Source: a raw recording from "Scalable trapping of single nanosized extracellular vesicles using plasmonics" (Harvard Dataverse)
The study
The authors manipulate single nanosized extracellular vesicles (EVs) in liquid on a gold nanohole chip (geometry-induced electrohydrodynamic tweezers), using an a.c. electric field, which drives fluid flow, and a 973 nm laser. There are no cells; EVs are passive, moved only by diffusion and applied forces.

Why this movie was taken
It is one of several recordings of EVs under different field and laser settings. Commercial FITC-labelled CD63+ exosomes (30-150 nm; source cells unknown) are imaged by fluorescence, shown in grey; EVs are unresolved bright spots. The chip has 5 x 5 traps, seen as dark discs with their surrounds, each with a central plasmonic aperture. Fixed specks may be debris. The red circle is the authors' mark of the laser position. The 3.5 kHz field is on in frames 1-40, off in 41-74 and on from 75. The laser is off in frames 1-25 and on at 6.3 mW from 26. The chip is moved relative to the laser near the end. 96 frames, 31.7 s of source playback; real frame interval and scale unknown. Compressed video, repeated frames removed, labels cropped, slightly blurred, fixed contrast.

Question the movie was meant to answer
How do EVs at laser-lit and unlit traps behave as the field and laser are switched and the chip is moved?

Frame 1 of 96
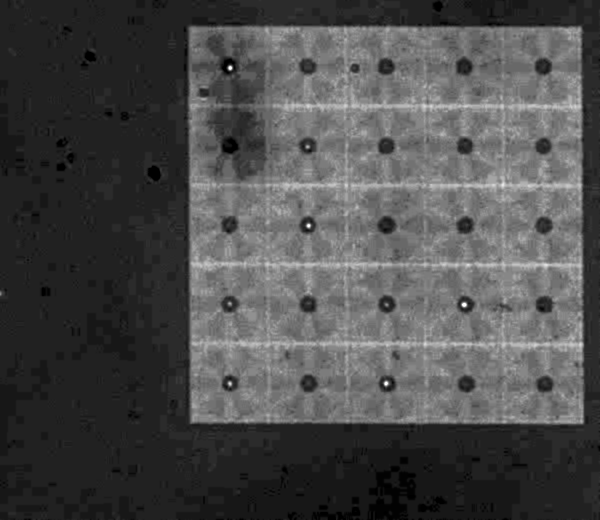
The system is a suspension of exosomes, lipid-bilayer vesicles that cells release when multivesicular endosomes fuse with the plasma membrane, carrying the tetraspanin CD63 in their membranes. Here they are cargo without any activity of their own: Brownian motion should scatter particles of 30-150 nm quickly, so a vesicle stays in one place only if flow, an optical force or adhesion to the gold holds it. In a related design, the a.c. field drives electro-osmotic flow along the surface from the surrounding hole pattern toward the unpatterned centre of each trap, where a vesicle can be held in a stagnation zone [PMC13002945]; the laser adds plasmonic attraction only at the aperture it lights. Switching the two separately asks which force holds each vesicle.

Now the field is on and the laser off. Eight of the 25 traps hold an FITC spot at the centre, six clear and two fainter, while the other 17 look empty, so exosomes probably have already been gathered by flow alone, at a low enough concentration to leave traps vacant. Unequal brightness may reflect vesicle size, CD63 label, height above the gold or more than one vesicle. Even the two faintest stand well above the centres of the empty traps, so they are more likely vesicles than aperture background. A single frame cannot separate trapped vesicles from stuck ones; switching the field off will test that.

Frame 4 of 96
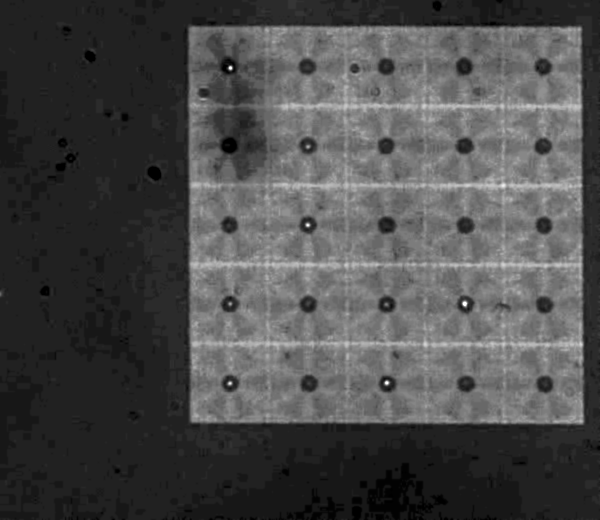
The same exosomes stay at the same traps under the field alone. All of the clearly FITC-bright centres persist, none is lost and no empty trap gains a vesicle. A free vesicle of about 100 nm in water would typically diffuse a few micrometres in a second, so one that stays put over this stretch of playback is probably being restrained, although the real frame interval is unknown. Converging electro-osmotic flow would do this by returning a vesicle toward the stagnation zone each time Brownian motion carries it away, but adhesion to the gold would look the same while the field stays on.

The vacant traps suggest that few exosomes are passing within reach of the flow. No vesicle is seen travelling inward, though a dim, fast or out-of-focus one could be lost in the bright background and compression. So far this shows stable occupancy, not capture.

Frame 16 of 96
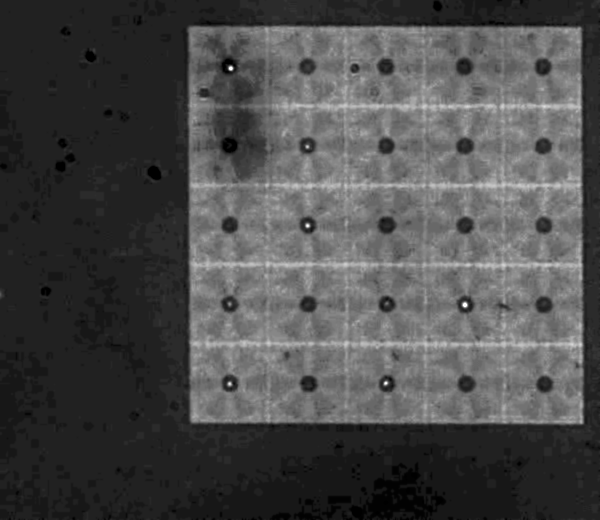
The exosomes remain held under the field alone, with no gain or loss: the same eight traps carry FITC spots, and the vacant ones stay vacant. The longer unchanged occupancy makes chance visits by freely diffusing vesicles less likely, and it still fits either converging electro-osmotic flow or adhesion to the gold.

All eight vesicles shift slightly back and forth within their traps, by roughly half a percent of the trap spacing and to a similar extent, dim and bright alike. That would be expected if flow confines vesicles that still undergo Brownian motion, whereas ones firmly stuck to the gold should stay put; on a chip filmed in the same way, a particle fixed to the surface wavers several times less. Compression limits how far such small shifts can be trusted, so they are a moderate hint of mobility. The absence of new arrivals again suggests that few vesicles are within reach of the flow. With the laser still off, laser-driven plasmonic attraction cannot be contributing.

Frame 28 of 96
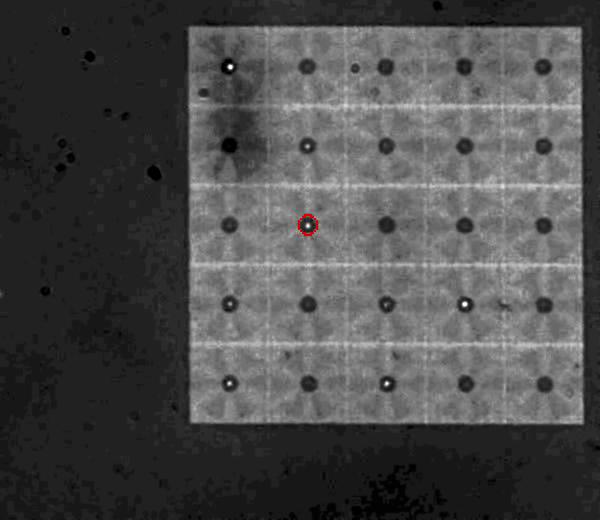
The laser now lights the trap in the third row, second column, which already held an exosome, so this vesicle should feel plasmonic attraction toward the aperture on top of any confinement by flow. Near a resonant aperture, the concentrated light polarises a vesicle's lipid and protein slightly more than the surrounding water and draws it toward the strongest field, but only within a very short range. The lit exosome stays at the trap centre with no clear change in position or brightness, so switching on the light did not visibly expel it, for instance through local heating. With the field still holding things in place, its staying does not yet show that the light is gripping it.

Vesicles at the unlit traps also remain, and no vacant trap fills. All of them keep shifting slightly about their trap centres, which fits vesicles that are confined but mobile rather than stuck.

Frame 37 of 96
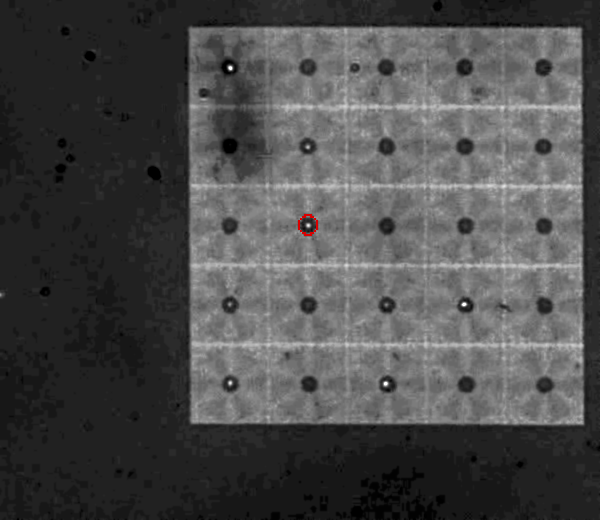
The exosomes stay where they were with both field and laser on, and no trap gains or loses one. At the lit trap, the vesicle keeps its central position and its FITC brightness, and no second vesicle visibly joins it. That fits a plasmonic attraction too short-ranged to recruit distant vesicles, although with so few free ones about, even a longer pull might bring in nothing. In related systems, laser heating combined with an a.c. field can stir the surrounding liquid; the vesicles in neighbouring unlit traps are not dislodged, so any such flow here is too weak to overcome whatever holds them.

The lit vesicle now wavers slightly less than most of its unlit neighbours, as expected if light adds to its confinement, though the difference is close to the compression limit. In a related chip, lighting one trap likewise adds an optical hold without disturbing particles at other sites [PMC13002945]. Flow, light and adhesion still cannot be separated at the lit trap; removing the field while keeping the laser on would test them.

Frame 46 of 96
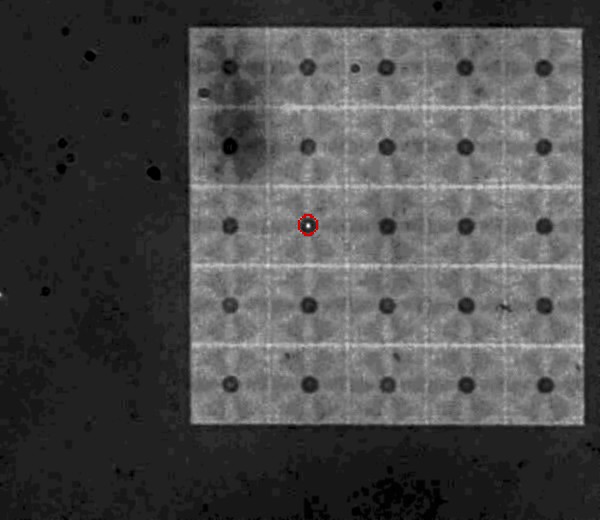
With the field off, the exosomes at the unlit traps escape, while the one at the lit aperture stays, so the converging flow had been confining the others and light can hold a vesicle without it. As soon as the field stops, the bright fourth-row vesicle is already beside its trap, and its neighbours in the fourth and fifth rows also step off centre, one of them reappearing on a different side of its trap in the next frame. The three in the left-hand column instead stay roughly over their traps while they fade and swell into blurred rings over about five frames. That is what Brownian spreading produces when it goes sideways for some vesicles and out of focus for others. Bleaching would not displace or blur them. In a related chip the field also holds a particle down, by attraction between its ionic double layer and the image charge in the gold [PMC13002945], so switching off would remove the vertical hold together with the returning flow. By now only the faintest blur remains at one or two unlit traps.

This largely rules out adhesion at the unlit traps, and the fainter centres that vanish were vesicles too. The lit exosome keeps its position and FITC brightness, as expected if plasmonic attraction at the aperture exceeds thermal agitation. Its neighbours' release makes chance sticking less likely, but laser-induced adhesion remains possible; only removing the light from it would test that.

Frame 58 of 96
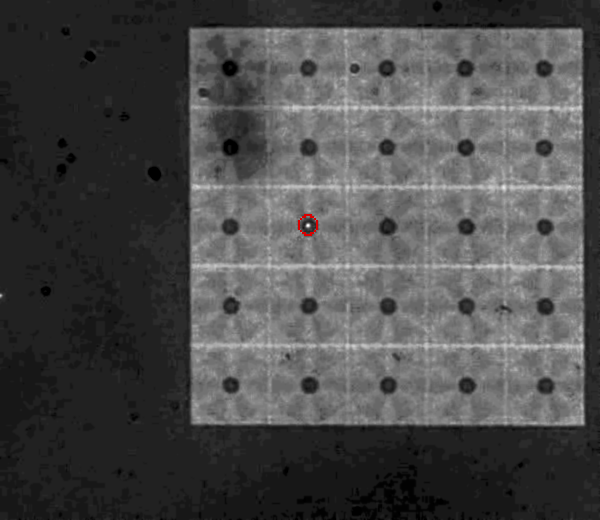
The lit exosome stays held by light alone while the field remains off and every unlit trap stays empty. It keeps its FITC brightness, with none of the sideways wandering or blurring seen as the other vesicles left, and it wavers markedly less than it did under flow, as expected of a vesicle in a tighter well. A free vesicle this small should have diffused away, so the longer hold favours a plasmonic well deep enough to resist thermal agitation.

The chip offers a small test of sticking. Since the laser came on, the whole array has crept by about 2.5% of the trap spacing, possibly through gentle warming of the chip or mount, yet the vesicle has stayed with the beam instead of riding with its trap. A vesicle glued to the gold should have moved with it. I trust this only modestly, because the flow-held vesicles also lagged the creep slightly before they left, so an imaging offset is possible. The spot is unlikely to be leaked laser light, because it was there before the laser came on and did not clearly brighten then.

The steady FITC signal gives no sign that the vesicle is bursting or losing its label, although damage that left the label in place would not show. No released vesicle visibly returns to any trap, as expected if they have dispersed and, without converging flow, nothing gathers them again.

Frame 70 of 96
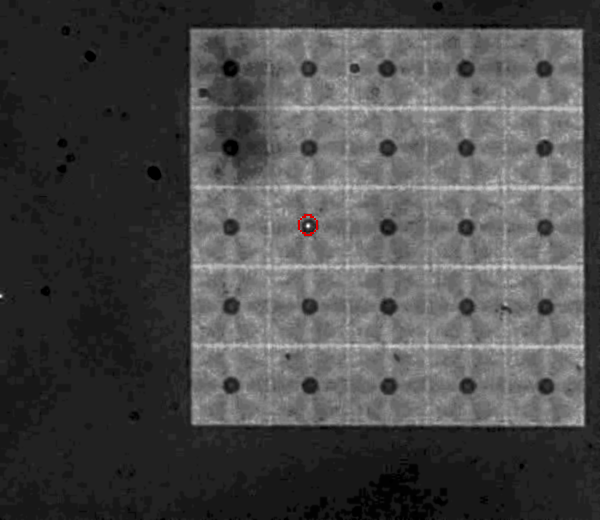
The field is still off, and the lit exosome stays in the beam with steady FITC brightness while all the unlit traps remain empty. The chip's creep has now reached about 3% of the trap spacing, and the vesicle, still in the beam, has come to sit slightly off its own trap's centre. This again fits an optical hold outlasting thermal agitation and speaks modestly against firm sticking to the gold, although an imaging offset is not excluded.

The empty apertures add that bare gold and holes have no visible tendency to collect passing vesicles by themselves. The laser gathers none either: no second exosome arrives at the lit trap, so any convection or thermophoresis from its heating is not visibly delivering vesicles from the surrounding liquid, although few may be within reach. Light therefore appears to hold a vesicle that flow had already brought in, rather than to search for new ones. The vacant array also makes a clean baseline, so any vesicle that appears at an unlit trap once the field returns would be a new capture.

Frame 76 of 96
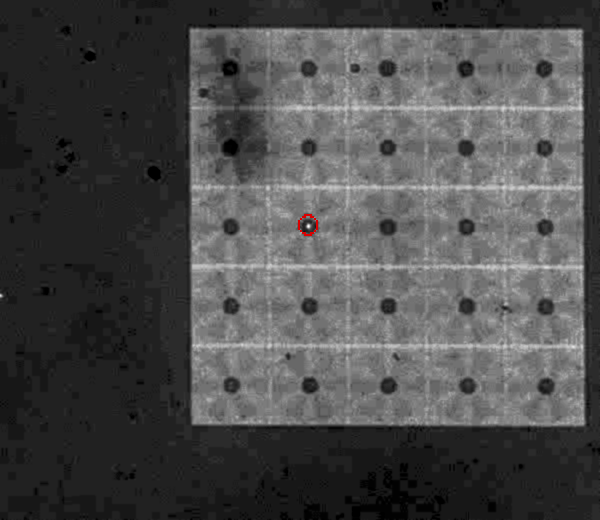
The a.c. field has just returned, yet no unlit trap has caught an exosome, while the lit vesicle stays at its aperture with no clear change in FITC brightness. Electro-osmotic flow normally starts within milliseconds of the field, so the pull toward each trap centre is probably already back. Around the switch the lit vesicle steps slightly toward its own trap's centre, from which it had been a little displaced, as a returning centring flow would do to a mobile vesicle. The step is only about one percent of the trap spacing and begins about a frame before the labelled switch, so it is a weak hint.

What is missing at the unlit traps is more likely cargo: the released vesicles have had the whole field-off period to diffuse away, and each must now be carried back from the surrounding liquid. Losing vesicles was quick because they only had to wander off a trap centre; refilling should be slower and depend on how many remain within reach. Only two frames have passed with the field on, so this does not yet count against recapture.

Restarting the flow does not dislodge the lit exosome, as expected if the flow converges close to the point where light already holds it.

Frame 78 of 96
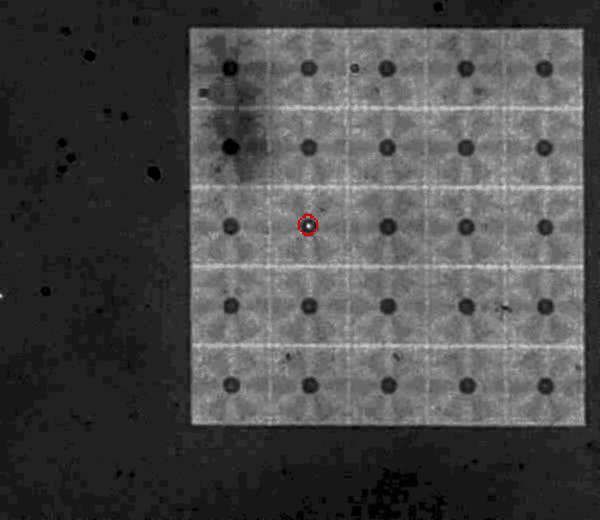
The system did not visibly change: with the field back on for a few frames, the lit exosome stays at its aperture with steady FITC brightness, and none of the 24 unlit traps has regained a vesicle. No exosome is seen moving inward either, though a dim or out-of-focus one could be missed.

The continuing vacancy fits a shortage of vesicles near the surface, so that recapture waits on the liquid bringing one within reach. The occupancy at the start probably built up over a period before the recording, so a few frames are too short to expect it to be restored. A weaker flow than before would also leave the traps empty, and only a new arrival would show that the unlit traps are working again. With flow and light now acting together on the lit exosome, its staying no longer separates them.

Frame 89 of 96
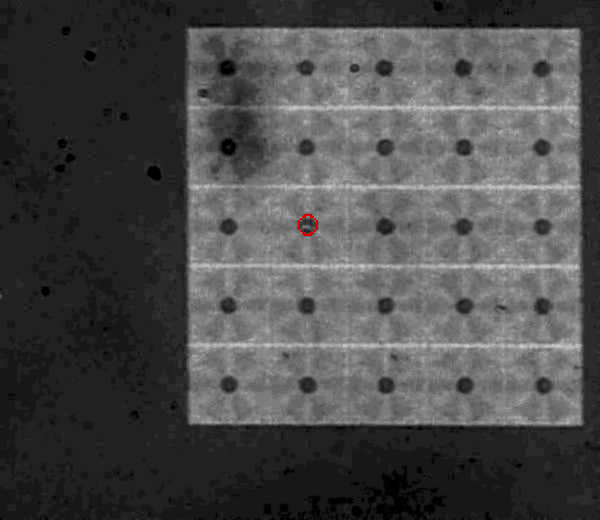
The lit exosome stays at its aperture with a steady FITC spot through most of this interval, held by flow, light or laser-induced sticking. The chip then starts to slide under the fixed laser, and in the current frame the vesicle's sharp spot is replaced by a faint streak along the direction of travel. This need not be release: the array's features are smeared along the same axis, so motion blur could spread the vesicle's signal too.

The shift is only a small part of the distance between traps, but plasmonic attraction falls off steeply, so even this may weaken the light's grip. The returned flow should then be what keeps a free vesicle near the moving trap centre, while a stuck one would simply ride with the gold. A sharp spot once the chip stops would show retention, but not distinguish these.

The unlit traps show no convincing recapture, which still fits scarce vesicles nearby.

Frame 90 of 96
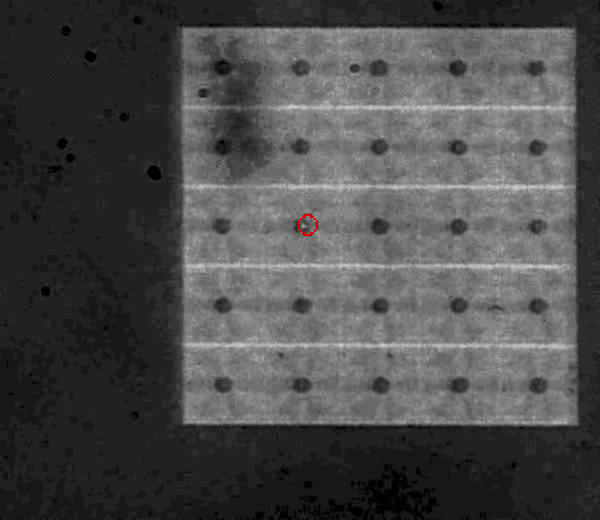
The exosome at the formerly centred trap is probably still with it. A faint, compact FITC spot is visible again within the laser mark, in place of the streak, while the chip has slid a further small fraction of the trap spacing. This favours motion blur over escape in the previous frame. The spot seems to lie toward the laser side of the displaced trap, but the authors' mark and compression obscure it, so I cannot tell whether the vesicle rides exactly with the aperture or lags behind it.

The laser is now off-centre, so plasmonic attraction at this aperture has probably weakened, leaving the converging a.c. flow to restrain a free vesicle. Adhesion to the gold would also carry it along. If the spot really lags, firm sticking becomes less likely, so its position over the next frames matters.

A slightly paler centre at the rightmost third-row trap is too weak, in a moving frame, to count as recapture.

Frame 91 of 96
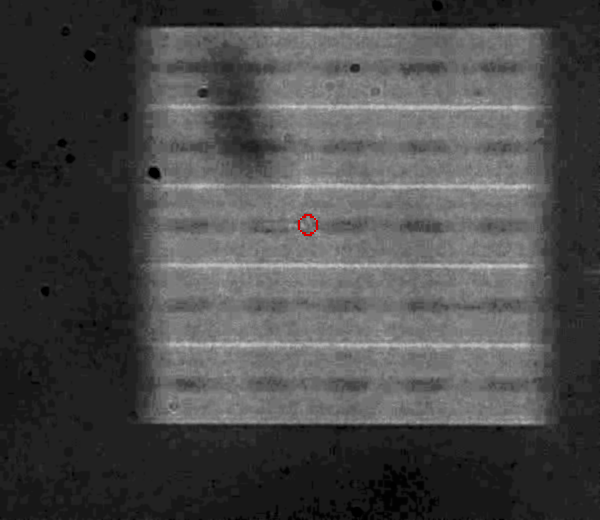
The exosome has lost the laser's support at its original trap. The chip has jumped about 40% of the trap spacing, so the light now falls between the second and third traps of the row, far beyond the reach of plasmonic attraction at either aperture. The FITC spot is no longer compact. A vesicle left behind in the stationary light should look as sharp as the specks that stay fixed while the array smears, yet no clear spot remains inside the mark, so it probably was not held there by the beam itself.

A faint bright smear lies between the blurred second trap and the laser mark. It is probably the vesicle in motion, trailing behind its trap as a loosely confined particle would, though next to the mark it cannot be read with confidence. The a.c. flow moves with the array and could draw the vesicle along, and liquid close to the gold is carried with the surface, which limits drag. A vesicle stuck to the gold should instead smear evenly about the trap's own path. Recapture at the unlit traps cannot be judged until the chip slows.

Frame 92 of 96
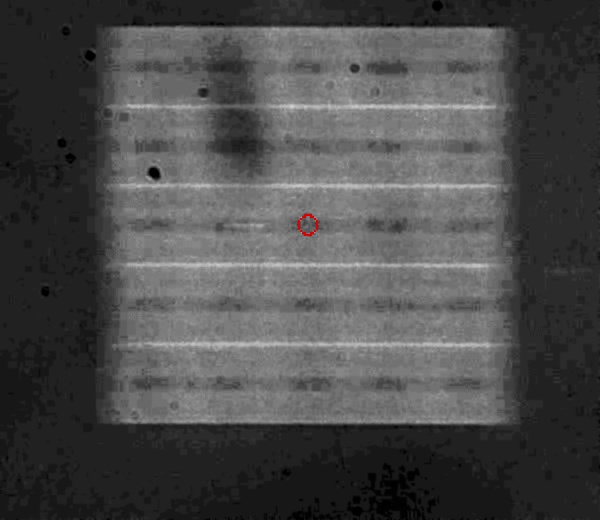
The exosome has very probably travelled with its original trap. A distinct FITC streak now lies along the direction of travel at the second trap of the third row, and no other trap shows one, so this is more likely the vesicle smeared by motion than aperture background. It favours carriage over escape.

The chip has slid about a full trap spacing, bringing the third trap of the row to the laser, so light no longer acts on the vesicle's own aperture. The streak is displaced toward the trailing side of its trap, by roughly 10-15% of the trap spacing more than the streak of a bright particle that rides on the surface beyond the array. Both are smeared by the same motion, so the vesicle appears truly to lag, as expected of one confined loosely by the converging a.c. flow that moves with the array, and not of one stuck to the gold. Blur and compression leave the size of the lag uncertain.

The third trap shows no vesicle, so arrival of the laser has not visibly drawn one in.

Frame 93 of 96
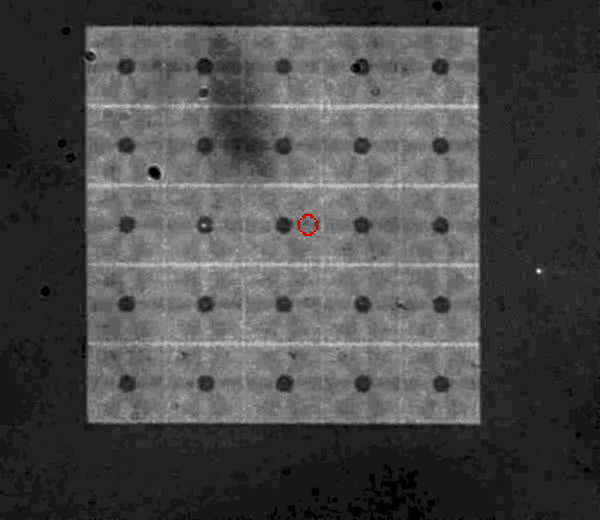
The exosome has stayed with its original trap through the chip's movement: now that the array is sharp again, a compact FITC spot sits at the centre of the second trap in the third row. This confirms carriage. The light has passed the third trap and lies more than one full spacing from the vesicle, so plasmonic attraction cannot be holding it. Converging a.c. flow, which moves with the hole pattern, probably took over as the light moved away: the vesicle lagged while the chip moved and is centred again once it slows, as expected if flow returns a free vesicle to the stagnation zone.

Firm sticking to the gold now looks unlikely, because a stuck vesicle should neither lag nor recentre, although the lag was read through motion blur. A bright spot beyond the array was streaked during the movement and is sharp again now, keeping its distance from the array edge, so it probably is an adhered vesicle or debris, a reminder that adhesion is possible here.

The third trap remains empty after the laser's passage, and no other trap shows clear recapture.

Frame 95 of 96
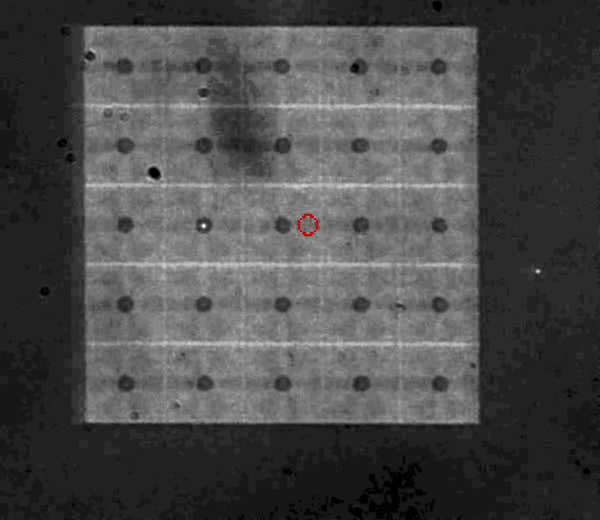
The exosome remains at its original trap with no laser on it, most likely restrained by the a.c. flow. Once the chip pauses, its FITC spot becomes brighter and sharper at the trap centre than in frame 93, so the dimness then was probably leftover motion blur or compression rather than lost label. A free vesicle settling back into focus as the flow recentres it could add to this, but the frames cannot show it.

The chip now seems to be starting to slide again in the same direction: the array has shifted slightly, with a faint ghost along its leading edge. The exosome's spot moves with its trap, with no resolvable lag over so small a step.

Several unlit traps look slightly paler at their centres, but faintly and as the array softens, so this is not recapture. The earlier lag and recentring favour flow over sticking, but a test with both field and laser off is missing.

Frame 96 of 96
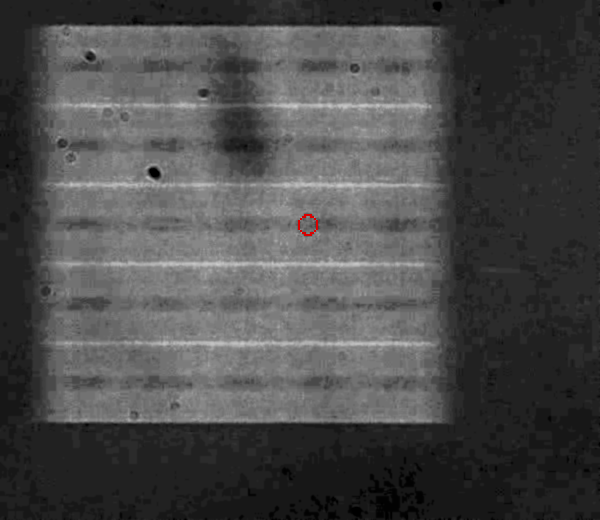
The exosome's fate in this second slide cannot be read, because the chip has jumped roughly half a trap spacing and its FITC spot is smeared beyond recognition. This is not evidence of release. The bright particle beyond the array, which probably rides on the surface, is also drawn out into a faint line, and the vesicle reappeared at its trap after a similar loss of its compact spot in frame 91. Converging a.c. flow may be carrying it again, but the movie ends before the array sharpens.

The light now falls near the blurred fourth trap of the row, with no visible vesicle drawn in, and no unlit trap shows recapture.

Overall, the recording supports two grips: field-dependent flow that confines exosomes at unlit traps, and a hold at the lit aperture that survives without the field, probably plasmonic. The first slide shows a vesicle carried after the light moved away, lagging and then recentring, which fits flow better than laser-induced sticking without fully excluding it. Recapture was never seen.

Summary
Exosomes here are passive cargo: Brownian motion disperses them unless something restrains them. With the a.c. field alone (frames 1-25), eight of 25 traps held an FITC spot, six clear and two fainter, probably confined by electro-osmotic flow converging on each centre, as in a related chip [PMC13002945]. The laser (from frame 26, about 8 s of playback) caused no visible change at its trap, which was already occupied. When the field stopped (frame 41, about 13 s), vesicles at the unlit traps wandered off sideways or blurred out of focus and were essentially gone by frame 46, while the lit one stayed throughout the field-off period, probably held by short-range plasmonic attraction. After the field returned (frame 75, about 24 s), no unlit trap clearly regained a vesicle. The chip began sliding at frame 89 (about 29 s), and the formerly lit vesicle was carried with its trap, lagging during the movement (frame 92) and sharp at the centre again by frames 93-95, away from the laser. Motion blur hides its final fate. Real times are unknown.

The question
The movie answers it partly. It shows clearly that retention at unlit traps needs the field: exosomes stay through frame 40, start leaving in 41 and are essentially gone by 46. It also shows that the lit exosome stays without the field (frames 41-74). After the field returns, the unlit traps remain as empty as before through frame 88 and show no convincing recapture later, so renewed trapping there is not demonstrated. During the slide, the vesicle is a faint smear in 91, but 92-95 show it at its original trap after the laser has moved off. Flow probably carries it. Firm sticking is unlikely, because the vesicle lagged a surface-bound particle during the slide and then recentred, and because it had not followed the chip's slow creep under the laser. A companion recording of what looks like the same chip begins with a vesicle at this trap that later moves two traps along under strong laser-driven flow. If it is the same vesicle, it was not stuck. Field and laser were never both removed from it in this movie. In another companion recording, a vesicle stayed with both off after a 100 Hz pulse, so adhesion can probably occur on such chips. Frame 96 is unreadable.

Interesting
First, trapped exosomes differ several-fold in FITC brightness (frames 1-40), and the brightest reach the display ceiling. This could reflect size, CD63 copy number, clustering or height above the gold. The difference is clear, its cause is not. Two-colour imaging with a membrane dye and a CD63 antibody, with independent sizing, would separate these.

Second, light may hold a vesicle more tightly than flow. All eight vesicles wavered by about half a percent of the trap spacing under the field alone, and the lit one wavered roughly three times less under light alone (frames 47-70). A flow-held and a light-held vesicle in a companion recording differ in the same direction. I am moderately confident, because the shifts approach the compression limit. Tracking raw frames against fixed beads, over several field and laser strengths, would measure the stiffness of each trap.

Third, the lit exosome kept nearly steady FITC brightness from frame 28 to 88, losing no more than about a tenth, suggesting no gross rupture or label loss. I am moderately sure of the steady signal, but not of intact membrane or cargo. A lumenal dye, a membrane dye and local temperature measurement during trapping, followed by release with both field and laser off, would test integrity and sticking.

